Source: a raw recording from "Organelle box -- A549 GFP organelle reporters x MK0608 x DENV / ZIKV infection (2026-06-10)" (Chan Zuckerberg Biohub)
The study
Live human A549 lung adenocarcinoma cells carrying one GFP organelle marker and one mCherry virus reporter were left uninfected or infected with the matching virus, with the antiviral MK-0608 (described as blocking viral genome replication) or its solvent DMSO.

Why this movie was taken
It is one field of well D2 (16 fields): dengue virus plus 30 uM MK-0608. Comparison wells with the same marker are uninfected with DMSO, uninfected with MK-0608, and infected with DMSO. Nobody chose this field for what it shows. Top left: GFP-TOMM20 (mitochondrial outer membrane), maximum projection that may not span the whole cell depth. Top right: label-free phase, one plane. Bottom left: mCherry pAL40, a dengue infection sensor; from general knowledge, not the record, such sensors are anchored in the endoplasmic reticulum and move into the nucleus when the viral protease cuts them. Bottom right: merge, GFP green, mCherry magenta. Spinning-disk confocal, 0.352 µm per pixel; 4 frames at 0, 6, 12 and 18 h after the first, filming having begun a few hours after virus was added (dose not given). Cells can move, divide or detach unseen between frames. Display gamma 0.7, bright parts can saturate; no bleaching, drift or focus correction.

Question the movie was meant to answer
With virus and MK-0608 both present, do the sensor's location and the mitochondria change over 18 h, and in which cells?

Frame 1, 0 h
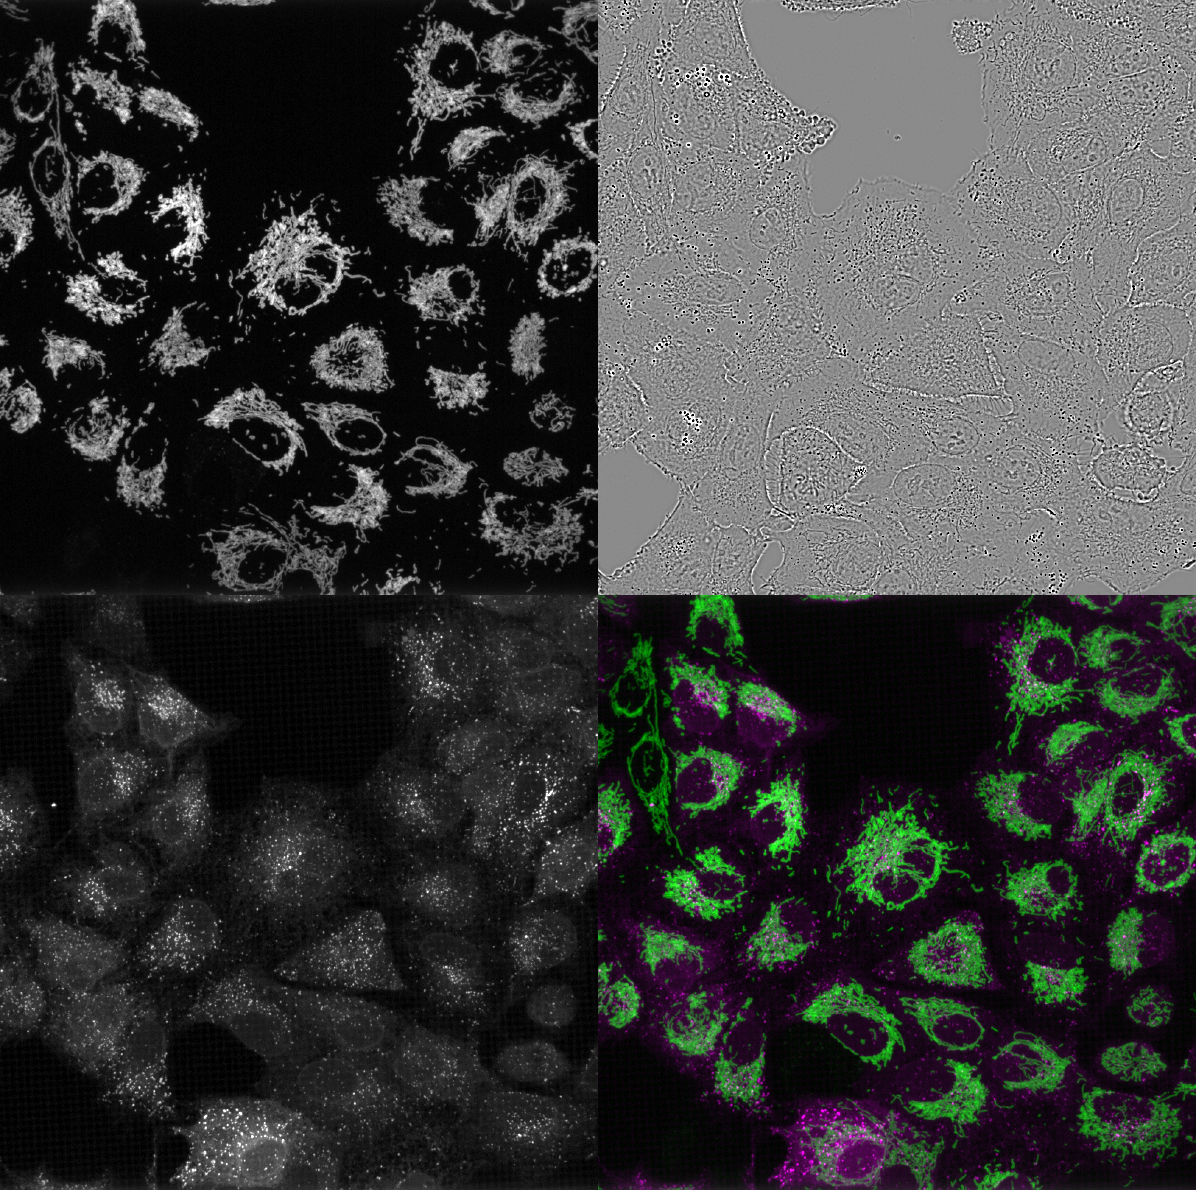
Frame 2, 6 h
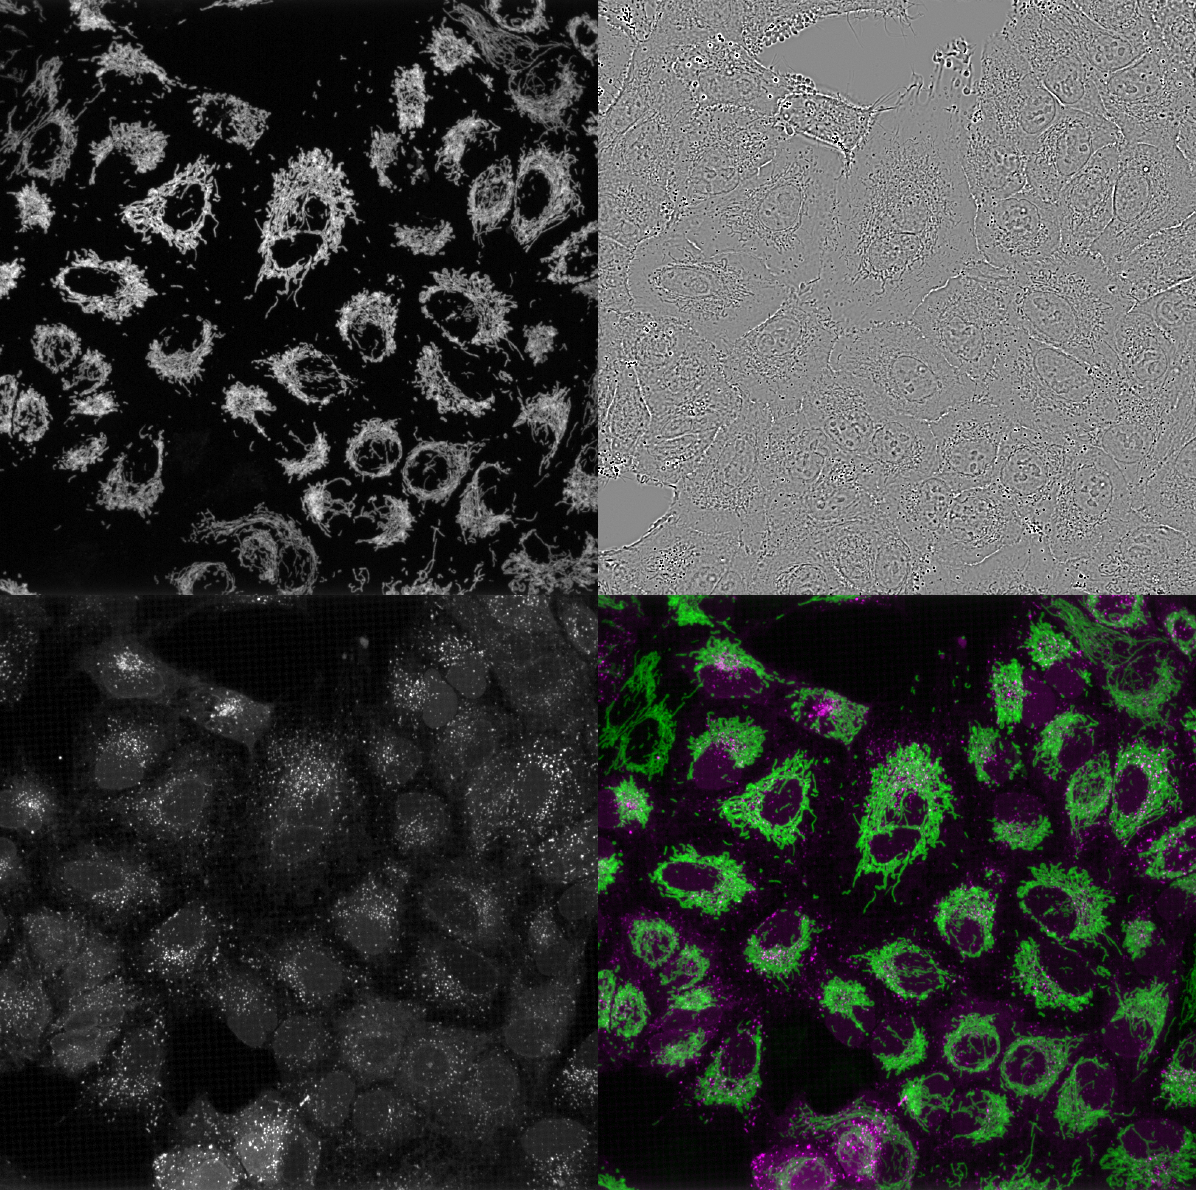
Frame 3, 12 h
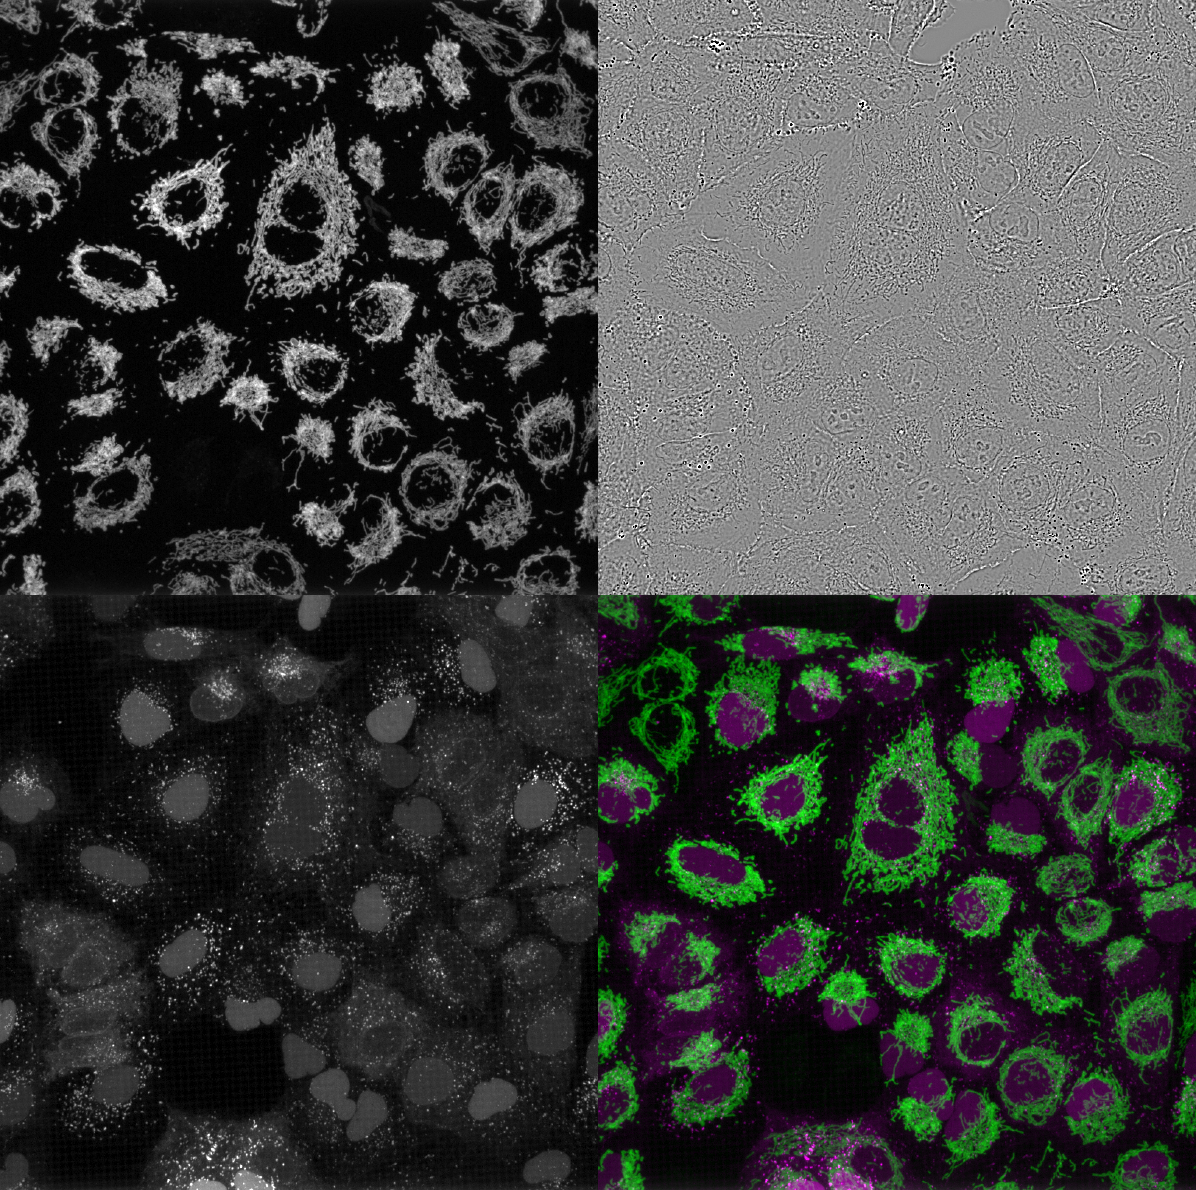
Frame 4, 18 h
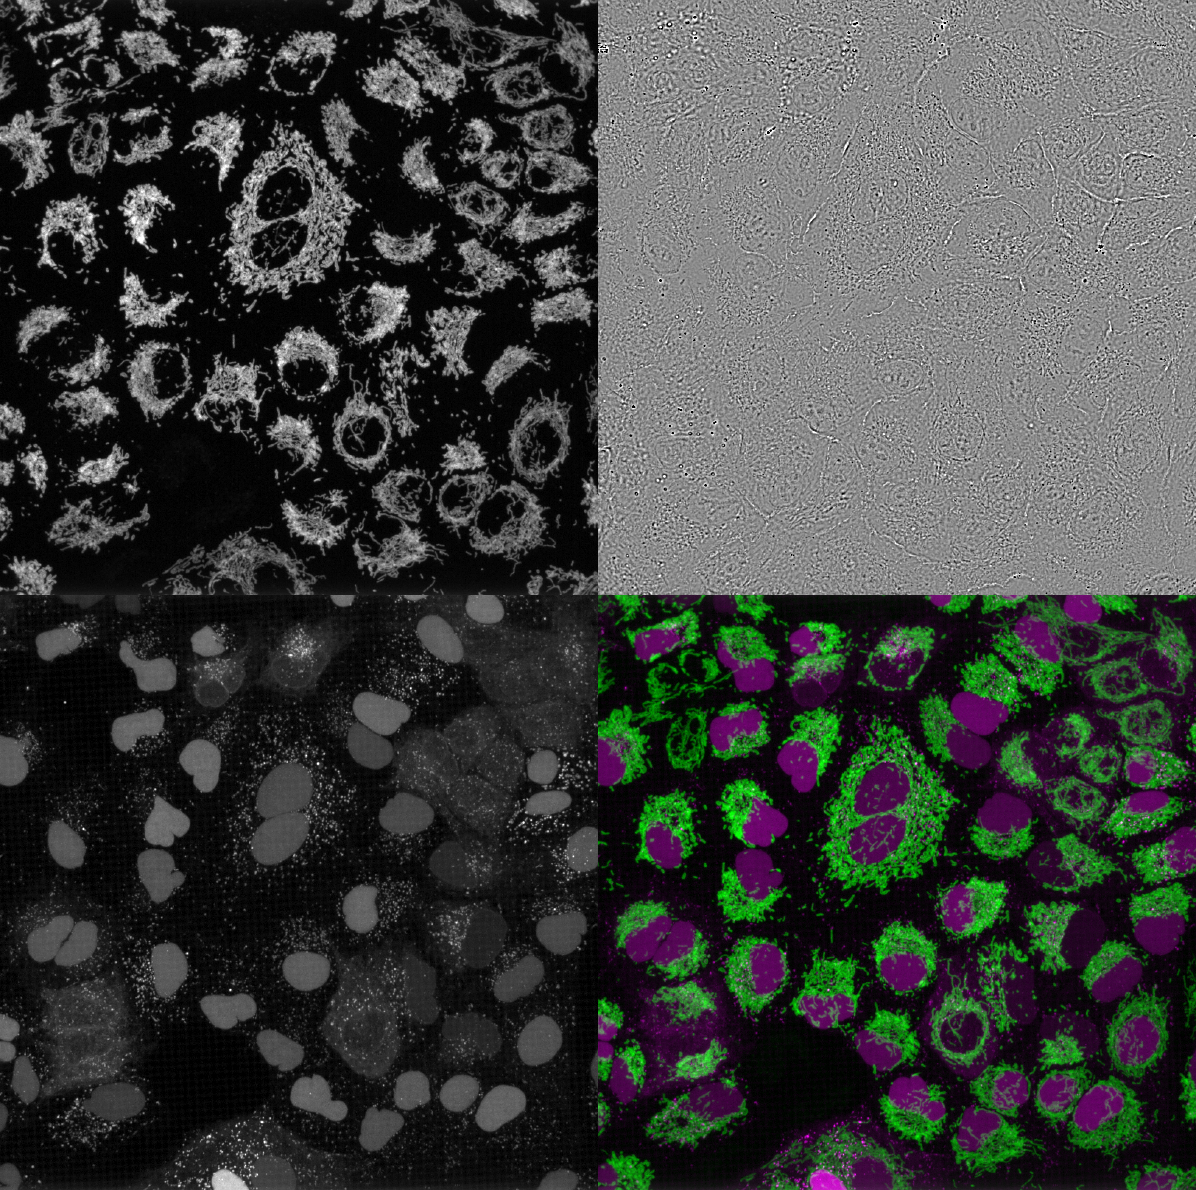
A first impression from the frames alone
MK-0608 seems to delay dengue sensor conversion by about 6 h without preventing it, and many cells then convert in one interval. Frames: nuclei are only faintly filled at 6 h, many are strongly filled at 12 h with dimmer surrounding haze, and most readable cells are filled at 18 h. My notes record wide conversion by 6 h in two infected DMSO fields and no nuclear shift in one uninfected MK-0608 field. Established: a nucleoside analogue should block genome copying, but not translation of incoming genomes or protease already made. Inference: protease eventually passes the reporter's threshold in most cells. This could come from slow translation of input genomes, incomplete chain termination, slow conversion of the drug to its triphosphate, or falling drug level. A very sensitive sensor could report protease while virus yield is still strongly suppressed, so conversion may be a poor measure of drug efficacy.

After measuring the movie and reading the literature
Dengue sensor moves later with antiviral, not never
In one well given dengue virus and the drug MK-0608, the sensor that reports viral protease had moved into the nucleus in 87 of 114 scored cells by 18 h, about six hours later and less completely than in one infected well without the drug; whether the drug caused the difference, and how, is untested.

Dengue makes protease as soon as its genome is translated, but makes a lot only once genomes are copied. The sensor is understood to sit on the endoplasmic reticulum and go to the nucleus when cut, so it reports protease rather than RNA. MK-0608 is a nucleoside analogue aimed at copying.

What cannot be tested comes first. There is one well per arm, no RNA or titre, no replication-dead virus, and drug timing is unrecorded. Cells were not matched one by one for density and sensor level. So the timing difference is seen; the drug as its cause, and the mechanism, are inferred.

The observation holds for the fields measured. In two drug fields, cells with nuclear/cytoplasmic ratio above 2 were 3/70 at 6 h, 48/94 at 12 h and 87/114 at 18 h. In two vehicle fields they were 44/69, 72/74 and 92/96. An automatic count agrees in order and timing. Two uninfected drug fields showed no conversion: 0/17 scored cells at 18 h in one, and none by eye or above detector noise in the other. Shared contrast, low saturation, distinct frames and overlapping starting sensor argue against simple artefacts. Projection can blur cytoplasm into nuclei, but that pulls the ratio towards 1 and cannot produce the high ratios.

Two parts of the first reading need trimming. It is not just a shift: 21/114 drug cells were unconverted at 18 h against 3/96, with a 2-3 times lower median ratio. And conversion in one interval is not special: the vehicle well did it more sharply, and in D2_13 only 22/46 had converted at 12 h.

The likeliest cause is ordinary (inference, about 55%): 30 uM is only a few times the quoted 5-15 uM EC50, so copying is slowed, not stopped. A difference in virus per cell remains a real rival, because vehicle fields were sparser at the start; it is weakened, not excluded, by C2_14, which had as many scored cells and still converted early. That incoming genomes alone suffice is possible, but no image here bears on it directly.

The claim that such a sensor is a poor efficacy measure is not supported. In the nearest paper opened (PMC5697845), a dengue protease biosensor fell with 2'-C-methyladenosine dose in agreement with virus yield; no yield was measured here. If the drug caused the delay, a single late yes/no score would understate it.

No paper accompanies the record. Related reporters convert from about 8-12 h, and MK-0608 in A549 is published as a fixed 24 h endpoint. What is left as new is a coarse live conversion count under this drug, from one well: a new case of a known kind, of modest interest.

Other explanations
1. Well-to-well difference in virus per cell, density or cell state, not the drug. For: one well per arm; vehicle fields are sparser at 0 h (empty area 0.34-0.39 against 0.20-0.22). Against: starting sensor overlaps (0.076, 0.098 against 0.089, 0.089); both fields per arm agree; at 6 h C2_14 had as many scored cells (41) as the drug fields (37, 33), yet 29/41 converted against 3/70. Not excluded. About 17%.

2. Translation of incoming genomes alone drives conversion, with copying fully blocked. For: entry and translation precede the drug's step. Against: nothing here separates it; near-complete clearance of cytoplasm is less natural, though slow accumulation to a threshold at high virus dose could do it. About 13%.

3. Drug added late or slowly activated, so some copying escaped. For: timing is not recorded; filming began a few hours after virus. Against: for Zika in Vero, adding 7DMA up to about 10 h after infection lost little potency, at 178 uM, a different virus, cell and dose. About 14%.

4. Drug alone, crowding, mitosis or bleaching moves the sensor. Uninfected MK fields, which are more crowded, stay unconverted (0/17 scored; detector 1 and 1 at 18 h). About 1%.

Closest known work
Nearest: PMC5697845 (opened, passages): dengue NS3-protease biosensor in BHK-21 with 2'-C-methyladenosine, a close relative, at 2.5-20 uM added after a 3 h infection at MOI 5. Same: protease readout under a 2'-C-methyl nucleoside, with a dose-dependent fall consistent with virus yield. Differs: 24 h endpoint, HRP absorbance, no single-cell kinetics. Left as new: a four-point live count of conversion under MK-0608 in A549, from one well.

PMC9640912 (opened, passages): FlavER ER-to-nucleus dengue reporter; translocation from about 8 h. Same sensor principle; no replication inhibitor in the passages read.

PMC12336820 (opened, passages): same reporter family; onset about 12 h for one motif and motif-dependent; no polymerase inhibitor in the passages read.

PMC12928577 (opened, passages): MK-0608 active against DENV2 in A549 by envelope staining at 24 h, MOI 2; about 100-fold RNA reduction in keratinocytes. Same drug and cell line; fixed endpoint, pre-treatment in its screen.

PMC4862633 (opened, passages): 7DMA (the same compound) on Zika in Vero; time of addition, EC50 range. No live sensor.

The 2021 Pahmeier dengue reporter paper is cited by PMC9640912 but was not found in the searches and not read.

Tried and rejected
First segmentation script returned no output; replaced in a check. That detector misses lobed and touching nuclei (C2_15 at 18 h: 36 detected against 40/43 seeded) and picks up bright cytoplasm in dense uninfected cells, so per-cell seeds were added. Seeds were placed by eye with condition known, a possible bias; automatic counts agree in order and timing. Sensor-negative and mitotic cells were left out, and some nuclei were missed. Rejected: a special synchronous wave; a pure 6 h shift. Not done: per-cell matching for density and sensor level, 0 h seeds, uninfected DMSO wells, mitochondrial shape. D2_15 refused by limit. Sharpness fell over time in every movie; not corrected.

